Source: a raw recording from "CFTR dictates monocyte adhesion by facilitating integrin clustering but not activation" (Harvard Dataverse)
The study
The authors ask how CFTR, the channel mutated in cystic fibrosis, affects monocyte adhesion and the integrins involved. Flow-chamber movies were recorded on three days, with or without the chemokine CCL2 and with 0, 10 or 50 µM CFTR inhibitor.

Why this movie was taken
It is one field of many, recorded so that conditions could be compared; it was not chosen for what it shows. Here there is 10 µM inhibitor (compound and timing not recorded) and no CCL2 (inferred from the folder label). The paper describes a chamber coated with P-selectin and ICAM-1. The monocytes' source, the shear stress and the time since perfusion began are unknown. Single panel, transmitted light with DIC-like relief; nothing is fluorescent, so integrins cannot be seen. Dark bands at top or bottom appear to be channel walls. Flow runs right to left (inferred from motion). 193 raw frames, 0.1 s apart (inferred), 0 to 19.2 s; about 0.97 µm per pixel (inferred), so the field is about 500 µm wide. Contrast is fixed, with no registration or shading correction. 'Adherence' names the assay, not each cell's behaviour.

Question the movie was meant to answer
How do monocytes treated with CFTR inhibitor, without CCL2, behave on the coated surface under flow?

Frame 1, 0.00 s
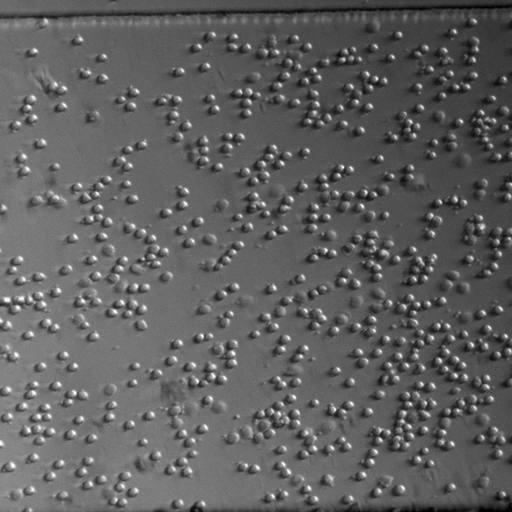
Monocytes are being carried through a flow chamber that stands in for an inflamed vessel wall, with P-selectin and ICAM-1 on its floor, according to the paper. In known leukocyte biology, PSGL-1 on monocyte microvilli forms short-lived bonds with P-selectin, so cells tether and roll. β2 integrins such as LFA-1 and Mac-1 can then bind ICAM-1 and stop the cell, and a chemokine such as CCL2 normally speeds their switch to high affinity. Here CCL2 is absent and CFTR is partly inhibited, so the test is whether these cells still hold, roll or let go under shear.

Several hundred cells already lie at or near the surface, so accumulation began before recording. Most are compact, roughly 10 µm spheres with sharp relief in one focal plane, without obvious spreading or a leading edge. They are denser upstream and often sit in short chains and clumps, which could reflect capture of passing cells by bound ones, pre-existing aggregates or uneven coating. Scattered among them are broader, low-contrast discs, either flattened cells or cells out of focus. A single frame cannot separate arrested cells from rolling ones, and integrin state is invisible; displacement in the coming frames must tell.

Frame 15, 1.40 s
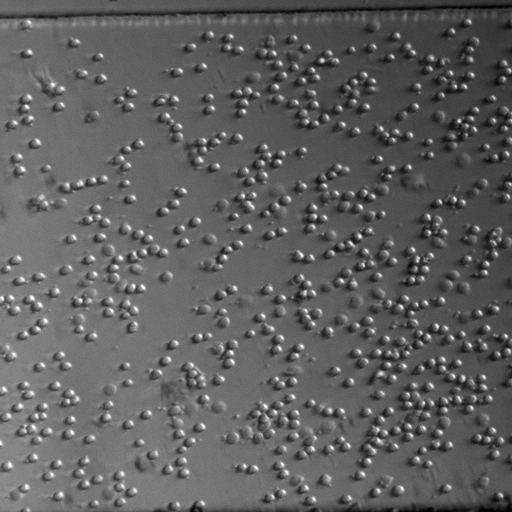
Most of the compact monocytes are rolling, or creeping in short steps, rather than arrested. Isolated moving cells went about 1–6 µm downstream in 1.4 s, typically 2–3 µm, and a few cells went 10 µm or more, so they usually travel at about 2 µm/s. That is far slower than unattached cells usually drift under shear, and it is of the order reported for mouse neutrophils rolling on P-selectin, about 5 µm/s [PMC4928115]. It fits P-selectin–PSGL-1 bonds forming at the leading edge as they break at the rear. LFA-1–ICAM-1 contacts may add drag, but this cannot be seen.

Speeds differ between neighbours: some compact cells hardly move while others close in on them, so chains and clumps shuffle their members. This weakens the idea that all were fixed, pre-formed aggregates, and suggests slow cells act as obstacles or capture points.

Most of the broad, low-contrast discs stayed in place, so they are probably flattened, firmly attached cells rather than out-of-focus cells in the stream. Without an untreated comparison, the rolling cannot be credited to the inhibitor.

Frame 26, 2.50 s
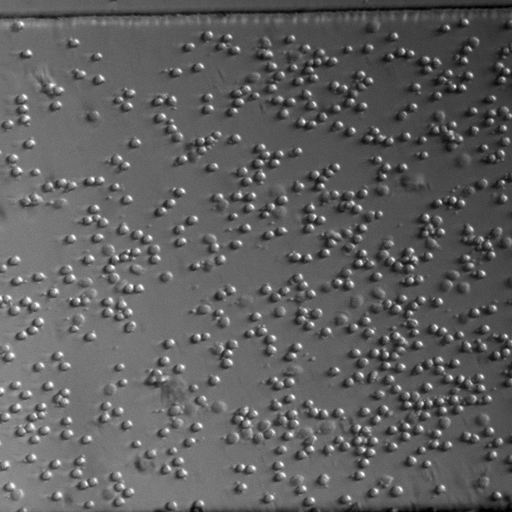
Most monocytes keep rolling at about 2 µm/s, but several clumps now lose their hold, slip downstream together and are slowed again. One group of about four or five compact cells, draped over a flat disc-like cell, hardly moved at first, then blurred at about 1.7–1.8 s and advanced roughly 15 µm in about 0.4 s, leaving the disc behind. It then slowed to under 10 µm/s with its members still touching. A second clump moved some 35–40 µm over the interval and ended against a slow cell.

Because these cells travelled as units, at least some clumps are held together by cell–cell contacts, which qualifies my earlier doubt about aggregates. In leukocytes generally, L-selectin–PSGL-1 bonds can link neighbours, though that is a guess here. A raised clump probably feels more drag while sharing fewer surface bonds, so a few failures release it until new tethers form. In mouse neutrophils on P-selectin, the break of even one load-bearing tether makes a cell jump forward [PMC4928115].

The discs mostly stayed put, consistent with firm attachment. Slipping and recapture suggest reversible tethering, but do not reveal integrin state or an inhibitor effect.

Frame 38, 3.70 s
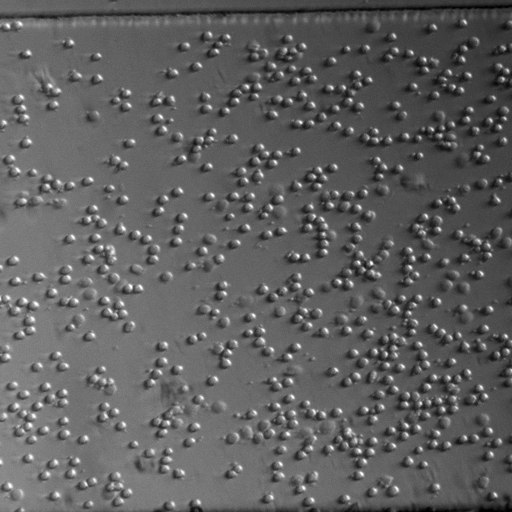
Rolling monocytes are now breaking up and rebuilding their clumps by slipping and being caught again, while most others still creep at about 2 µm/s. One tight group crept as a unit, then split at about 3.1 s. Its front members blurred and ran roughly 30 µm in about 0.4 s into a slower group, while others stayed behind as a column. Another clump slid off a disc-like cell and lengthened into a column, slowing without stopping. A third arrived from upstream and slowed abruptly.

The split shows that cell–cell contacts can yield under shear, so these clumps are loose and reversible. Probably a few P-selectin–PSGL-1 bonds fail together, load passes to the remaining ones, and the cells skip until new tethers form. Slower neighbours may help catch them, by collision or by weak adhesion.

Most discs again held their places. No widespread change to firm arrest appears, but integrin state and any inhibitor effect remain unresolved.

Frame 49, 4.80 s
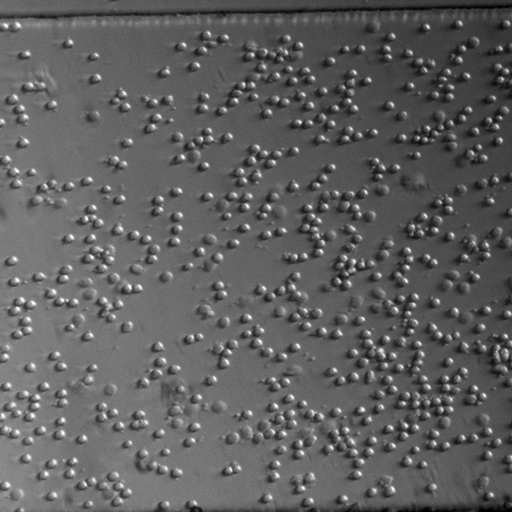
Rolling clumps are repeatedly caught on, and pulled off, the flattened, firmly held cells. Several groups of three to five compact monocytes slid roughly 20–45 µm in 1.1 s, and at least three left a broad disc uncovered where they had been. Most single cells moved only about 1–3 µm and a few barely moved, so slipping still belongs mainly to clumps.

The repeated uncovering of discs suggests that they act as capture points, holding rolling cells weakly by cell–cell contact or as an obstacle. A piled-up clump would then feel more drag while having fewer bonds to the coating. One upstream group stretched downstream onto a nearly stationary pair and slowed there. Another aggregate arrived at the upstream edge at about 4.2 s, crowded against cells already there and lingered.

Discs again stayed put, and compact cells did not visibly spread, so stable tethering and rolling dominate without a general shift to arrest.

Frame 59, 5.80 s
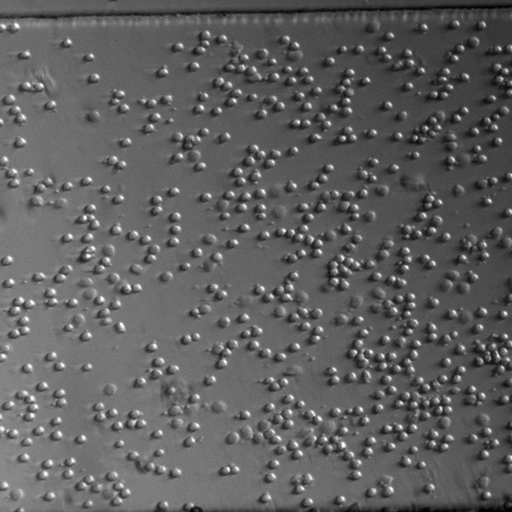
Rolling clumps continue to come off the flat cells, while the crowded aggregate that arrived at the upstream edge holds as a heap. Its overlapping monocytes shuffled past one another and crept only about 10 µm downstream as they closed on slower cells ahead, and at 5.8 s they still overlapped. Probably the lowest cells' P-selectin tethers, braced against these neighbours, carry the load of the cells above them, so the stack creeps faster than a single cell but does not yet break loose.

Elsewhere, clumps slid roughly 20–60 µm and uncovered discs that stayed in place. One left some members behind, and another blurred at about 5.3 s before catching against a slower cell and becoming sharp again by 5.8 s. This supports discs as temporary holding points, although uncovering alone cannot distinguish adhesion to them from simple obstruction.

Most single cells still advanced only about 1–3 µm, round and unspread, so slow rolling persists without a visible shift to arrest.

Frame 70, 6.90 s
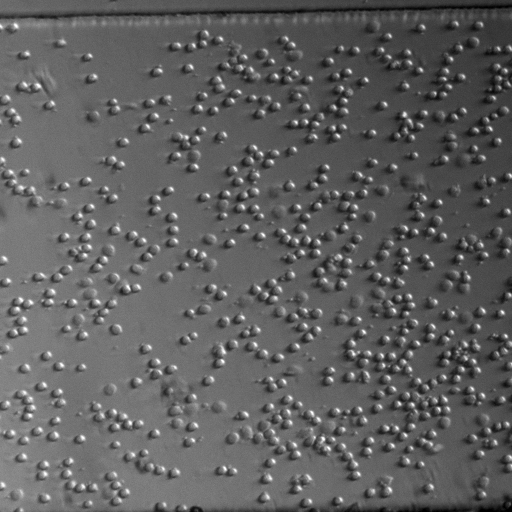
Clumped monocytes keep failing and re-tethering as groups while single cells roll steadily. The aggregate that entered at the upstream edge at about 4.2 s now breaks loose: it crept at first, then blurred and slipped roughly 25 µm between about 6.0 and 6.4 s, leaving a couple of members behind, and afterwards slowed sharply beside slower cells. The cells that went forward are still heaped together, so cell–cell contacts can outlast a burst of surface-bond failure, although the heap sheds some of its members. Probably many tethers gave way at once, then new P-selectin bonds or collision with neighbours braked the group.

A tight cluster of about eight cells instead opened gradually, its members shifting roughly 5–15 µm and exposing broad discs beneath them. Another clump slid about 20 µm off a disc that stayed put. Both support flat cells as temporary holding points, through weak adhesion or obstruction.

Most single cells advanced about 1–3 µm, still round, so there is no visible shift to arrest.

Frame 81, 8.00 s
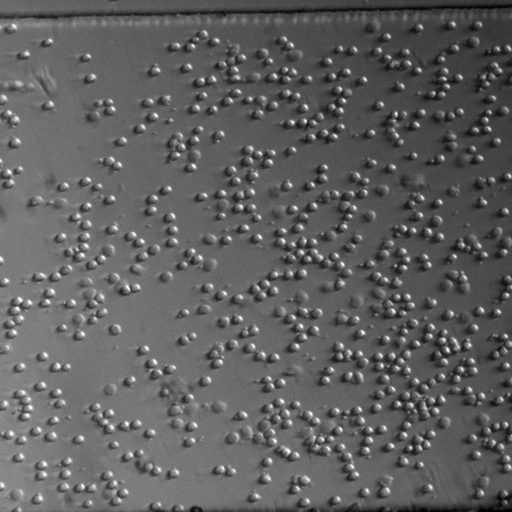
The rolling monocytes are still losing and regaining their hold in groups, and one heap shows how a slip can spread its members over the coating. The heap I described as opening gradually gave way soon after 6.9 s: its upper members slid roughly 20 µm in about 0.4 s and strung out beside slower cells, while two others trailed down to a separate row. Broad discs stayed behind. Probably the piled cells lost shared support together, and each then formed its own P-selectin tethers.

A second heap did the opposite. Its upstream cells slid onto the members ahead and packed more tightly, exposing a disc, so stalled neighbours can brake rolling cells and build clumps. Near the downstream edge, several cells left the field and another small group was blurring as it ran out, so slips do not all end in visible recapture.

Most single cells advanced only about 1–3 µm and stayed round, with no visible shift to firm arrest.

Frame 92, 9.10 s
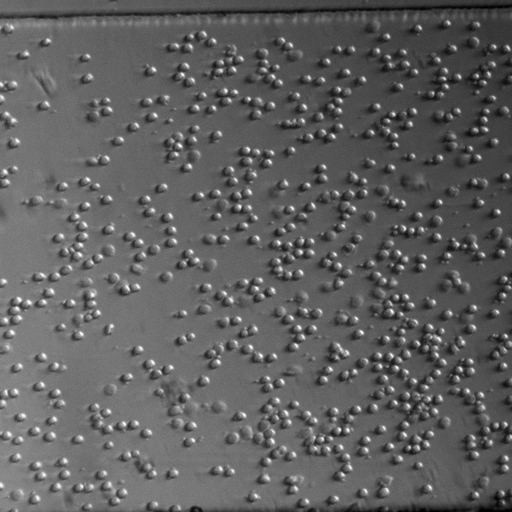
Rolling monocytes are now mostly building clumps, because cells that lose their grip run into slower neighbours downstream. In the dense upstream region, the heap that entered at about 4.2 s slid about 15–20 µm, fastest between about 8.4 and 8.7 s, then slowed as it piled onto cells ahead, leaving a few members behind. Nearby, a row of cells closed up abruptly at about 8.6–8.7 s, when two trailing members caught up with slow leaders to make a tight, overlapping cluster. Probably the trailing cells lost several P-selectin tethers at once, and collision or weak cell–cell contact braked them, restocking the clumps that later slip.

Release continues too: one small group slid off a disc that stayed put. Two sharp cells now sit where the small group was blurring toward the downstream edge, so some of it may have been re-tethered, though I cannot be sure they are the same cells.

Most single cells advanced only about 1–3 µm and stayed round, so rolling persists with no visible shift to arrest.

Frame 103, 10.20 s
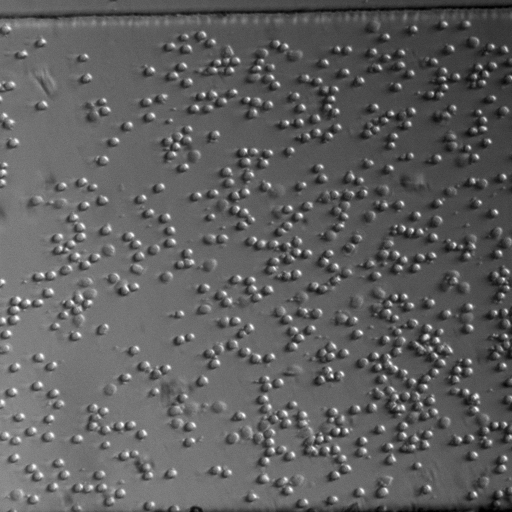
The monocytes' slips now end both ways, with some heaps growing and others settling. Upstream, a small group slid about 15–20 µm onto the slow heap ahead and tightened it. A trailing pair instead held until about 9.5 s, blurred, then ran some 25–30 µm into two slow cells and was braked by 10.0 s. Nearby, a tight pile crept about 15 µm and opened into a flatter group. Probably, shear works its upper cells down to the coating, where each can form its own P-selectin tethers.

Toward the downstream side, a clump slid roughly 20–35 µm off a disc that stayed put. One single compact cell also left a disc, advancing about 30 µm. That qualifies my view that slips belong mainly to clumps: perching on a flat cell, with little access to the coating, may be enough to weaken a cell's hold.

More cells gathered at the upstream edge. Most singles still crept a few micrometres, round and unspread, with no visible shift to arrest.

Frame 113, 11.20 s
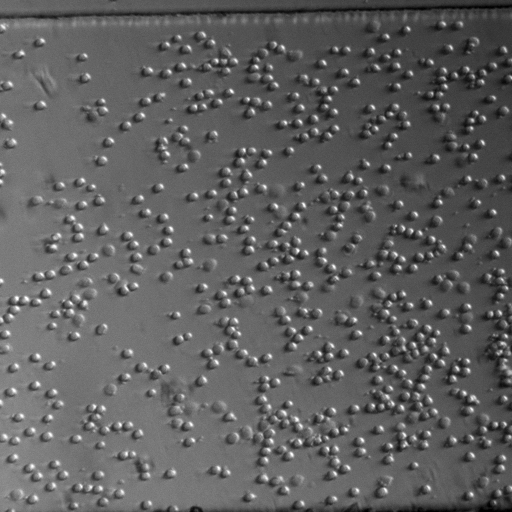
Monocytes keep slipping off the flat cells and one another, and piles are now mostly flattening onto the coating. In the dense upstream region, the tightest heap stayed overlapped until about 11.0 s, then opened with only about 10 µm of net advance. Just below it, another pile slid about 15–20 µm, mostly by 10.7 s, and lined up as a row behind slower cells. Probably its lower cells lost tethers together, letting upper ones reach P-selectin.

Loading onto flat cells shows as well as release: near the channel wall upstream, a small compact group moved about 15 µm and now lies against a disc that was bare at 10.2 s. This strengthens the idea of discs as holding points, though they may only obstruct. Elsewhere, small groups slid about 10–20 µm off discs that stayed put.

More cells crowded in at the upstream edge. Most singles crept a few micrometres, still round, so firm arrest is still not spreading.

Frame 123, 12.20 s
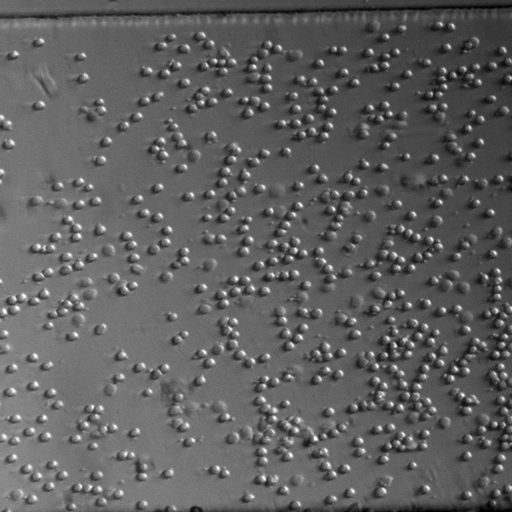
The crowd of monocytes at the upstream edge now gives way. The aggregate first piled up against slower cells, its overlapping members brightening as they probably rose out of the focal plane. Between about 11.7 and 11.9 s its front cells slid roughly 15–20 µm and strung into an oblique chain ending on a small, slow clump. Probably raised cells feel more drag while too few P-selectin tethers hold the base; collision and weak cell–cell contact then brake those that escape.

Downstream, the heap that had opened by 11.2 s is tightening again, so flattening was not a lasting step toward stable attachment. Below it, a row slid about 15–20 µm onto slower cells and became a pile, exposing a disc behind it. Heaps thus seem to cycle between spreading and stacking.

Most single cells still advanced only about 1–3 µm, round and unspread. Rolling continues without a visible shift to arrest, and neither integrin state nor an inhibitor effect can be read.

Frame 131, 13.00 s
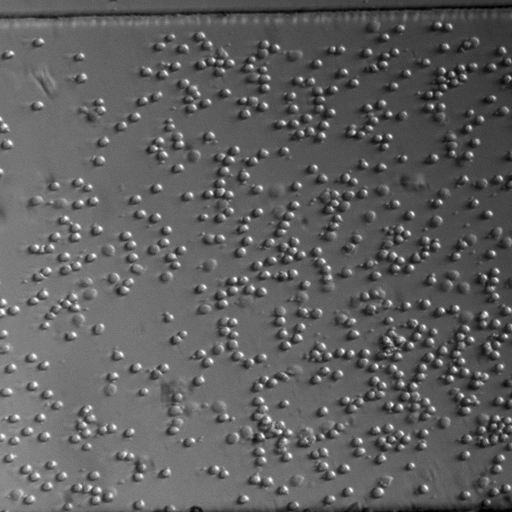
The monocytes go on exchanging failed tethers for new ones, and this time most of the slips end in capture. Near the upstream edge, a stacked chain slid about 20 µm, mostly by 12.5 s, and spread into a looser column. Closer to the lower channel wall, another aggregate of a dozen or so cells came in from upstream and, by about 12.7 s, had crowded against slow cells and a disc, where it slowed. In the dense heap downstream, overlapping cells packed tighter without travelling far. A row closer to the channel wall slid roughly 20 µm into a pile by about 12.5 s. Stalled leaders probably brake trailing cells that have lost P-selectin bonds.

Near the middle of the dense region, a small group held until about 12.7 s, then blurred and slipped some 20–25 µm by 12.9 s onto the area of the flat discs ahead. This adds to the evidence that discs catch cells as well as lose them, though adhesion and obstruction remain indistinguishable.

Most single cells still crept only about 1–2 µm in these 0.8 s, round and unspread, with no visible shift to firm arrest.

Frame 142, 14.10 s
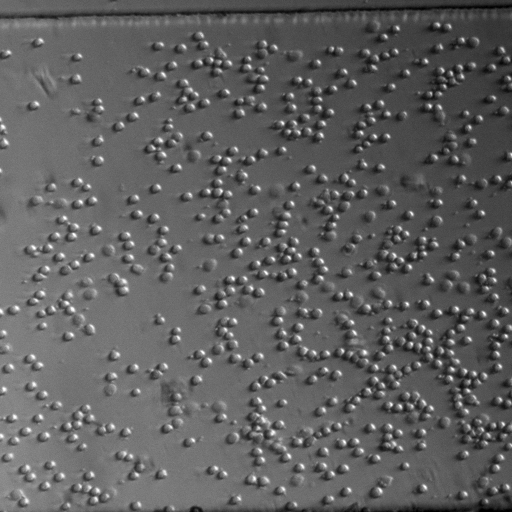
The monocytes' dense heaps are giving way and being caught again, leaving fewer stacks and more linked chains on the coating. The tightest upstream heap held until about 13.2 s, loosened, and by 13.6 s much of it lay some 25 µm downstream, piled on the slow cells ahead. It paused there until about 13.9 s, then opened into a row, with some material still blurred behind it at 14.1 s. Capture by stalled cells can therefore be only a brief stop. Probably the neighbours take up load until the upper cells find P-selectin for themselves or fall away.

The small clump just downstream strung out between about 13.7 and 13.9 s, its leaders closing up on a slow column. A pair of cells blurred and slid about 25 µm, mostly by 13.4 s, uncovering two discs that stayed put, again as expected for poorly tethered perching cells. The aggregate that came in near the lower wall did not break loose; it crept about 10 µm/s as a heap.

Most single cells crept about 1–3 µm and stayed round, with no visible shift to firm arrest.

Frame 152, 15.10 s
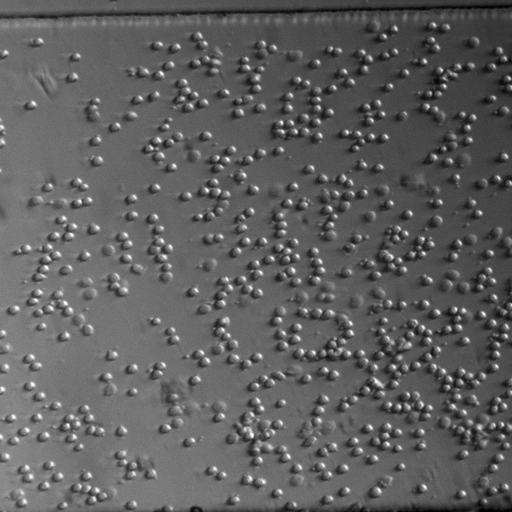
The monocytes in the dense upstream region mostly pass through capture this second, so slipping cells stack up on slow neighbours before some heaps fail again. The blurred material left behind at 14.1 s came sharp by about 14.4 s as it piled onto the chain just downstream, and it stayed caught there, crept and only slowly opened.

Cells from an oblique chain further upstream blurred and slid about 20 µm, then stopped against the slow heap ahead by 14.4 s. That pile held until about 14.9 s, its overlapping members brightening, then blurred and slipped again by 15.1 s. Probably the lower cells' P-selectin tethers carry the extra drag of the raised cells for about half a second before several fail together, which supports capture as a temporary stop.

Nearer the lower channel wall, cells left a pair of discs bare, and a heap downstream packed tighter.

Most single cells crept about 1–3 µm and stayed round, with no visible shift to firm arrest.

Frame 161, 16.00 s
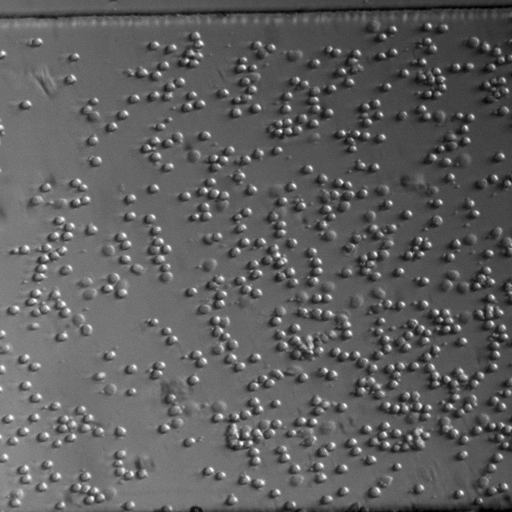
The monocytes repeat the hold-and-fail cycle, and two heaps show it as two steps. The aggregate that came in near the lower channel wall, which had only crept for about two seconds, blurred and slid about 25 µm, then came sharp by 15.6 s. It held for about 0.2 s, then slipped again and strung out onto a slow group ahead, leaving several members and a bare disc behind. Farther downstream, overlapping cells packed onto a chain by 15.4 s, held until about 15.8 s, then moved about 15 µm and stayed heaped. Fresh tethers or neighbours probably take the load only until the heap's extra drag breaks several P-selectin bonds at once, which strengthens the idea that capture is often a brief stop, though the first hold shows it can last longer.

The pile that was slipping at 15.1 s instead came sharp by 15.4 s and opened into mostly separate cells, as expected if its upper members reached the coating. Another clump slid about 20 µm and also slowed again.

More cells clustered at the upstream edge. Most singles crept only about 1–3 µm and stayed round, with no visible shift to firm arrest.

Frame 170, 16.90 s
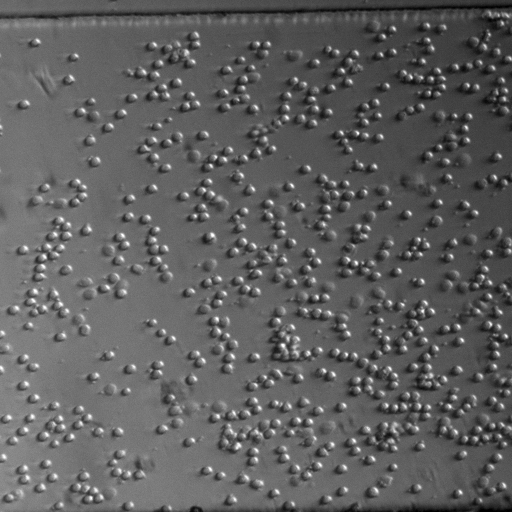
The monocytes' largest heap completes a hold-and-fail cycle, with neighbours first catching it and then giving way. In the dense region, trailing cells slid into a cluster by about 16.2–16.3 s, making a round stack of some fifteen overlapping cells. It barely moved until about 16.6 s, then blurred and slipped roughly 15 µm by 16.9 s, narrowing into a column still joined to a row of cells behind it. Its pile can be followed back, slip by slip, to the aggregate that entered at about 4.2 s: it has come some 200 µm at an average of about 17 µm/s, past single cells rolling at about 2 µm/s, dropping and gathering members on the way. Size therefore does not secure a heap. Probably only its lowest cells reach P-selectin, while every raised cell adds drag.

Nearer the upper channel wall, a compact cluster slipped some 20 µm downstream too, whereas another close by packed tighter. A smaller group slid about 15 µm, leaving discs bare, and a lower heap was slipping by 16.8 s.

Fresh cells crowded in along the upper wall upstream. Most singles crept about 1–3 µm and stayed round, so firm arrest is still not spreading.

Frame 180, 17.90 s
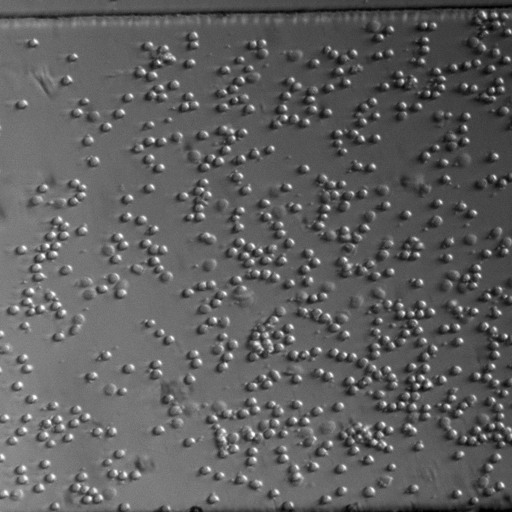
The monocytes' largest heap regains its hold and settles, which shows that a slip can lower a stack onto the coating. Its column was still blurred and sliding at about 17.1 s, came sharp by 17.4 s, and opened by 17.6–17.7 s into a broad patch of mostly separate cells. Probably more cells could then form P-selectin tethers and share the load. The relief was partial: by 17.9 s its downstream cells were overlapping again.

The lower heap re-stacked by 17.2 s, then strung out downstream, its front advancing some 25 µm onto slower cells. Nearer the upper channel wall, the blurred group that was slipping at 16.9 s ran on for about 25 µm, came sharp by about 17.3 s and was caught beside slow cells. Another group tightened onto stalled neighbours, while a third slid about 10 µm off a disc that stayed put.

The crowd along the upper wall upstream advanced and loosened. Most singles crept about 1–3 µm and stayed round, so rolling continues without a visible shift to firm arrest.

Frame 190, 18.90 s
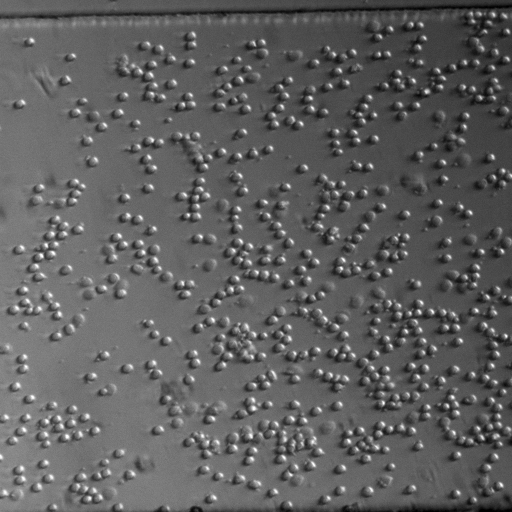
The monocytes' hold-and-fail cycle continues: the largest heap, only partly relieved at 17.9 s, splits and stacks again. Its overlapping downstream cells crept roughly 20 µm over the second and crowded beside flat discs, while upstream members fell behind as a separate group. Shear can therefore part cells whose tethers carry unequal loads, and spreading did not secure this heap.

The lower heap strung out by 18.2 s. Its front cells held briefly, blurred at 18.6–18.7 s and were caught among slower cells by 18.9 s, having advanced roughly 50 µm. Several P-selectin bonds probably failed together before neighbours braked them. Nearer the upper wall, one group slid about 35 µm onto slow cells, and another onto a disc that had been bare, which again supports discs as holding points, by adhesion or obstruction.

Most singles crept about 1–3 µm and stayed round. Rolling and reversible capture persist without a visible shift to firm arrest; an inhibitor effect cannot be judged from this field alone.

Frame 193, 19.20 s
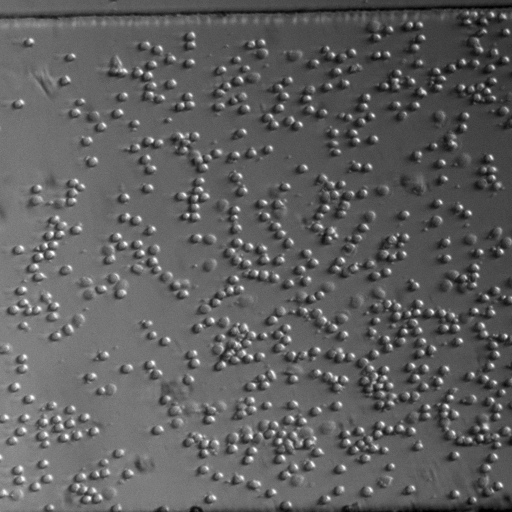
Monocytes end the recording as they have behaved throughout, with rolling groups slipping and being caught within tenths of a second. In the dense upstream region, trailing cells of a loose cluster slid roughly 10–15 µm onto slow leaders, mostly by 19.1 s, and stacked tightly. A small blurred group nearer the upper wall slid about 20 µm, left a disc bare and came sharp beside slow cells by 19.2 s. Another near the upstream edge advanced similarly and lined up as a column. The largest heap crept about 10 µm, still overlapping. Probably P-selectin tethers fail together and new ones, or stalled neighbours, brake the cells.

Most singles moved no more than about 2 µm in these 0.3 s, and stayed round. Over 19 s, these inhibitor-treated monocytes without CCL2 mainly rolled slowly, with reversible capture and no visible spread of firm arrest. Whether the inhibitor shaped this needs the untreated fields, and integrin state remains unseen.

